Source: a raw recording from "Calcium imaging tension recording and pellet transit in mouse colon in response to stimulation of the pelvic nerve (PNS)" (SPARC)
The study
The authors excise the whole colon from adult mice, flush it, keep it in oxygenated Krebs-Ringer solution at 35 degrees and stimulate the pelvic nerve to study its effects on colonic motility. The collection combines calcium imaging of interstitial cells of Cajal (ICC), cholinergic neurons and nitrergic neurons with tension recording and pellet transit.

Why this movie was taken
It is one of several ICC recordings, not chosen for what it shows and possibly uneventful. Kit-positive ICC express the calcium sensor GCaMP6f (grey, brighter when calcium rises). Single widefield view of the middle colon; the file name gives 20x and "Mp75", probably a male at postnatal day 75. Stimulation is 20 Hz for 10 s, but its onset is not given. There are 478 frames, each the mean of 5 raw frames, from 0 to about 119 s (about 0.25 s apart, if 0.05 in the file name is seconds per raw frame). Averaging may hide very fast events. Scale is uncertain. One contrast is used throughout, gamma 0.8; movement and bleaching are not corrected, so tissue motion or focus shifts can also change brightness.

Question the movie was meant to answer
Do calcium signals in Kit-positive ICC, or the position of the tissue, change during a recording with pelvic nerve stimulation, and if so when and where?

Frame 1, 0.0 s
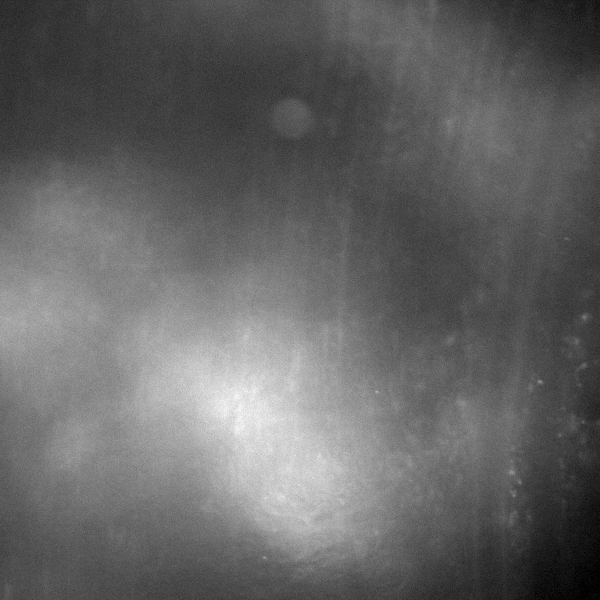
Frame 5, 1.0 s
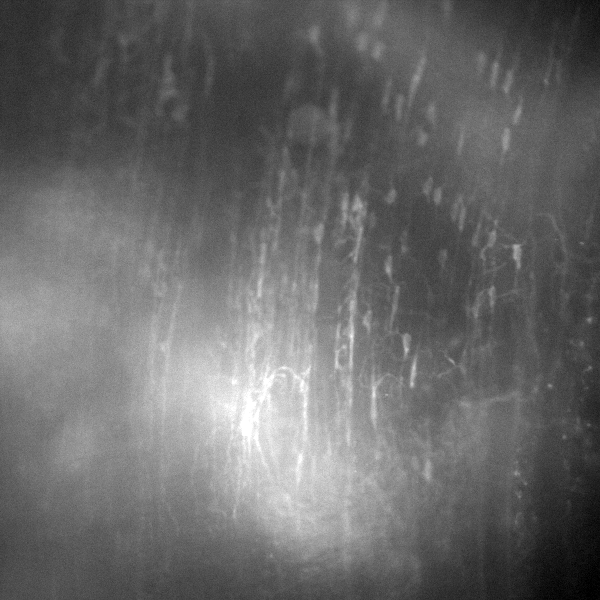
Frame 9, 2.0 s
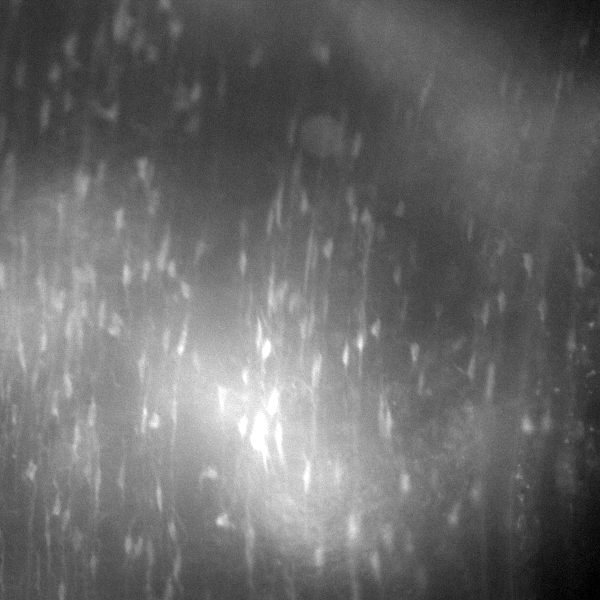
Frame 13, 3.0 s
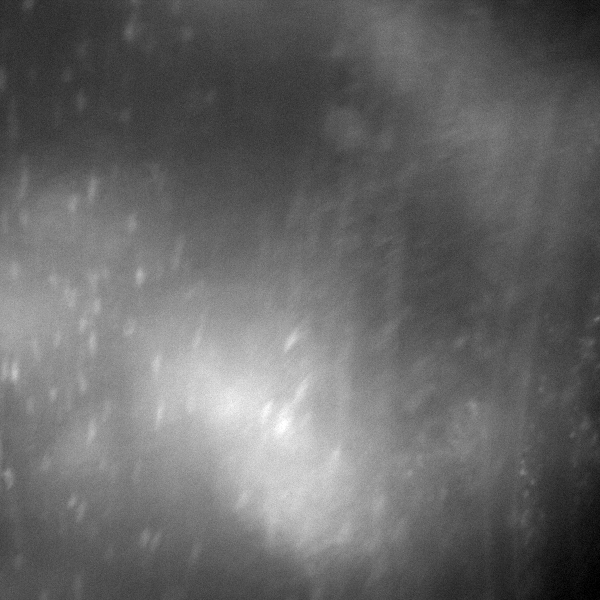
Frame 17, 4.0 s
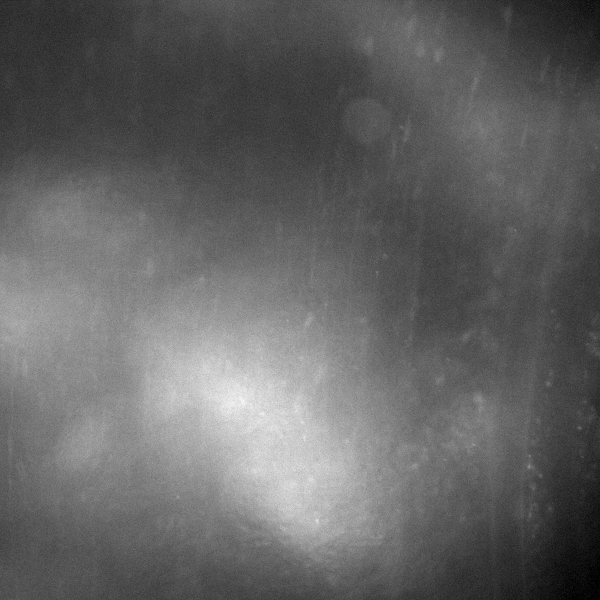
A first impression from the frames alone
The origin of the ICC waves wanders or jumps while the period stays near 4 s. Seen: about 30 waves recur every 4 s or so, running leftward, rightward, along the cells' long axis, outward from mid-field or almost synchronously. The reversal between the waves at 1 and 6 s occurs with the tissue in nearly the same place. From about 64 to 80 s the origin instead moves progressively from right through the middle to the left. Established knowledge: coupled pacemaker networks of colonic submucosal ICC can vary their activation sequence at steady frequency. Inference: both abrupt switching between competing sites and gradual migration occur here, and they may have different causes, such as noise in recovery versus a moving gradient of stretch or nerve input. The question this movie raises is whether the nerve-evoked contraction steers where the rhythm starts rather than how fast it runs.

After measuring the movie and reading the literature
Gut pacemaker wave briefly circles after tissue movement
In one excised mouse colon the starting side of the pacemaker cells' calcium waves shifts steadily from wave to wave, and in one episode after a large tissue movement the wave travels round the same patch of cells about twice, so what looked like a migrating origin is better described as a circling wave.

What could not be tested comes first. There is no stimulus time, unstimulated control, uncoupler or wider field, so no cause can be assigned, and the main finding is one episode in one of four ICC movies.

Interstitial cells of Cajal (ICC) pace the gut. Here they fire together about every 4 s as a calcium wave crossing the field. The first reader said the wave's starting place wanders or jumps while the rhythm holds. The wandering is real: fitted lags change sign repeatedly, and the first reversal is visible frame by frame. The rhythm is only roughly steady.

The wandering has an order. In three of three epochs the right side gains on the left, wave by wave, almost linearly. It does so before the large displacement beginning near 33 s, and the lag is the same in the last clear wave before it and the first after. In this movie the displacement did not visibly steer the waves. In two of three other ICC movies direction does change around it, and in one the interval also shortens. Steering remains open; 'where rather than how fast' is not supported.

The episode at 64-80 s, read as an origin migrating across the field, is better described as circling. With tissue movement corrected, activity runs from mid-field to the top, down the left, through the lower left and back to mid-field as the next wave begins there. The second lap is clean and visible in raw frames on nearly still tissue. The first has a 1.0 s gap on one path. The third runs along the image edge and was not found automatically. Winding appears in 67 of 1033 nested loops in three overlapping windows and in none of about 9,600 elsewhere in the movie; three other movies gave one borderline loop.

Processing is unlikely to create this. Averaging five frames limits timing to 0.25 s against a lap of about 4 s. Widefield superposition of two ICC layers and translation-only correction remain possible distortions, and cropping hides part of the left side.

My inference is that drift and circling belong together: lag builds to about half a cycle and the front curls. Against it, two other large jumps, one here and one in another movie, showed no winding. Slow drift ending in a rapid slip is described for small-intestinal contractions (PMC7494877), slips are modelled, and gut rotors are known from stomach and intestine mapping. What is left as new is one circling calcium wave in colonic ICC, seen cell by cell; searches covered titles and abstracts only. Whether it truly re-excites tissue is untested.

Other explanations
1. FIRST READER: noisy switching between competing sites plus a separate gradual migration. For: the 1-6 s reversal is abrupt, without winding. Against: 3 of 3 epochs drift nearly linearly, and the 64-72 s jump is a wrap of about one cycle. 0.3; it may hold for the 1-6 s reversal.
2. CONTRACTION OR NERVE INPUT STEERS THE ORIGIN. For: 2 of 3 other movies change direction around the displacement; the circling follows the displacement. Against in this movie: dx is -0.63 at 29.6 and at 38.4 s, drift is similar before and during, dx does not correlate significantly with tissue x position within an epoch (rho -0.46, -0.45, +0.48; p 0.19-0.29; n 7-9, weak). 'Where rather than how fast' fails in 22_0207, where the interval falls from about 9.5 to 6.0-6.8 s. 0.25 here; untestable across preparations without stimulus time.
3. TWO FOCI, mid-field and lower left, timed so as to look like circling. For: the 1.0 s gap in lap 1 and the edge position of the left side. Against: lap 2 progresses around all sides and closes at the next cycle. 0.15.
4. MOTION OR FOCUS ARTEFACT. For: registration is translation only, and tissue moves during laps 1 and 3. Against: lap 2 occurs on nearly still tissue, and no winding appears during the larger motion at 33-40 s, where 88-160 loops closed. 0.05.
5. TWO ICC LAYERS superposed in the widefield image. Not excluded. 0.12.

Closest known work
PMC7494877 is the nearest opened (passages): mouse small-intestine contractions. Same: phase difference grows slowly then rapidly at a 'dislocation'. Differs: diameter maps at centimetre scale, small intestine, no cells imaged, no rotation.
PMC7806270 (passages): submucosal ICC calcium, mouse proximal colon. Same: Kit-GCaMP6f network waves at 14.9 per min. Differs: no nerve stimulation; no drift, slip or rotation in the passages read; not read whole.
PMC4740389 (passages): coupled-oscillator model with phase slips and dropped waves. Differs: one-dimensional chain, small intestine.
PMC5775268 (passages): review defining functional re-entry/rotor in gut slow waves from stomach and intestine mapping. Differs: electrical mapping; its cited originals not opened.
PMC8520224 (search result only): electrode mapping of human distal colon.
LEFT AS NEW: one episode of a calcium wave circling in a colonic ICC network, seen cell by cell.

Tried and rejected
Hilbert phase singularities: persistent at about 69-74 s, but counts are noisy in quiet intervals in every movie, so not used for specificity. Fixed-image loop test: missed the episode, one stray at 113 s. Plane fit at 67.9 s (r2 0.13): wave not planar. Three firm laps, claimed in my first draft: narrowed, since lap 1 has a gap and lap 3 is edge-limited and not found automatically. Speed in mm/s not given, scale uncertain. A literally migrating source at 64-80 s: not supported.

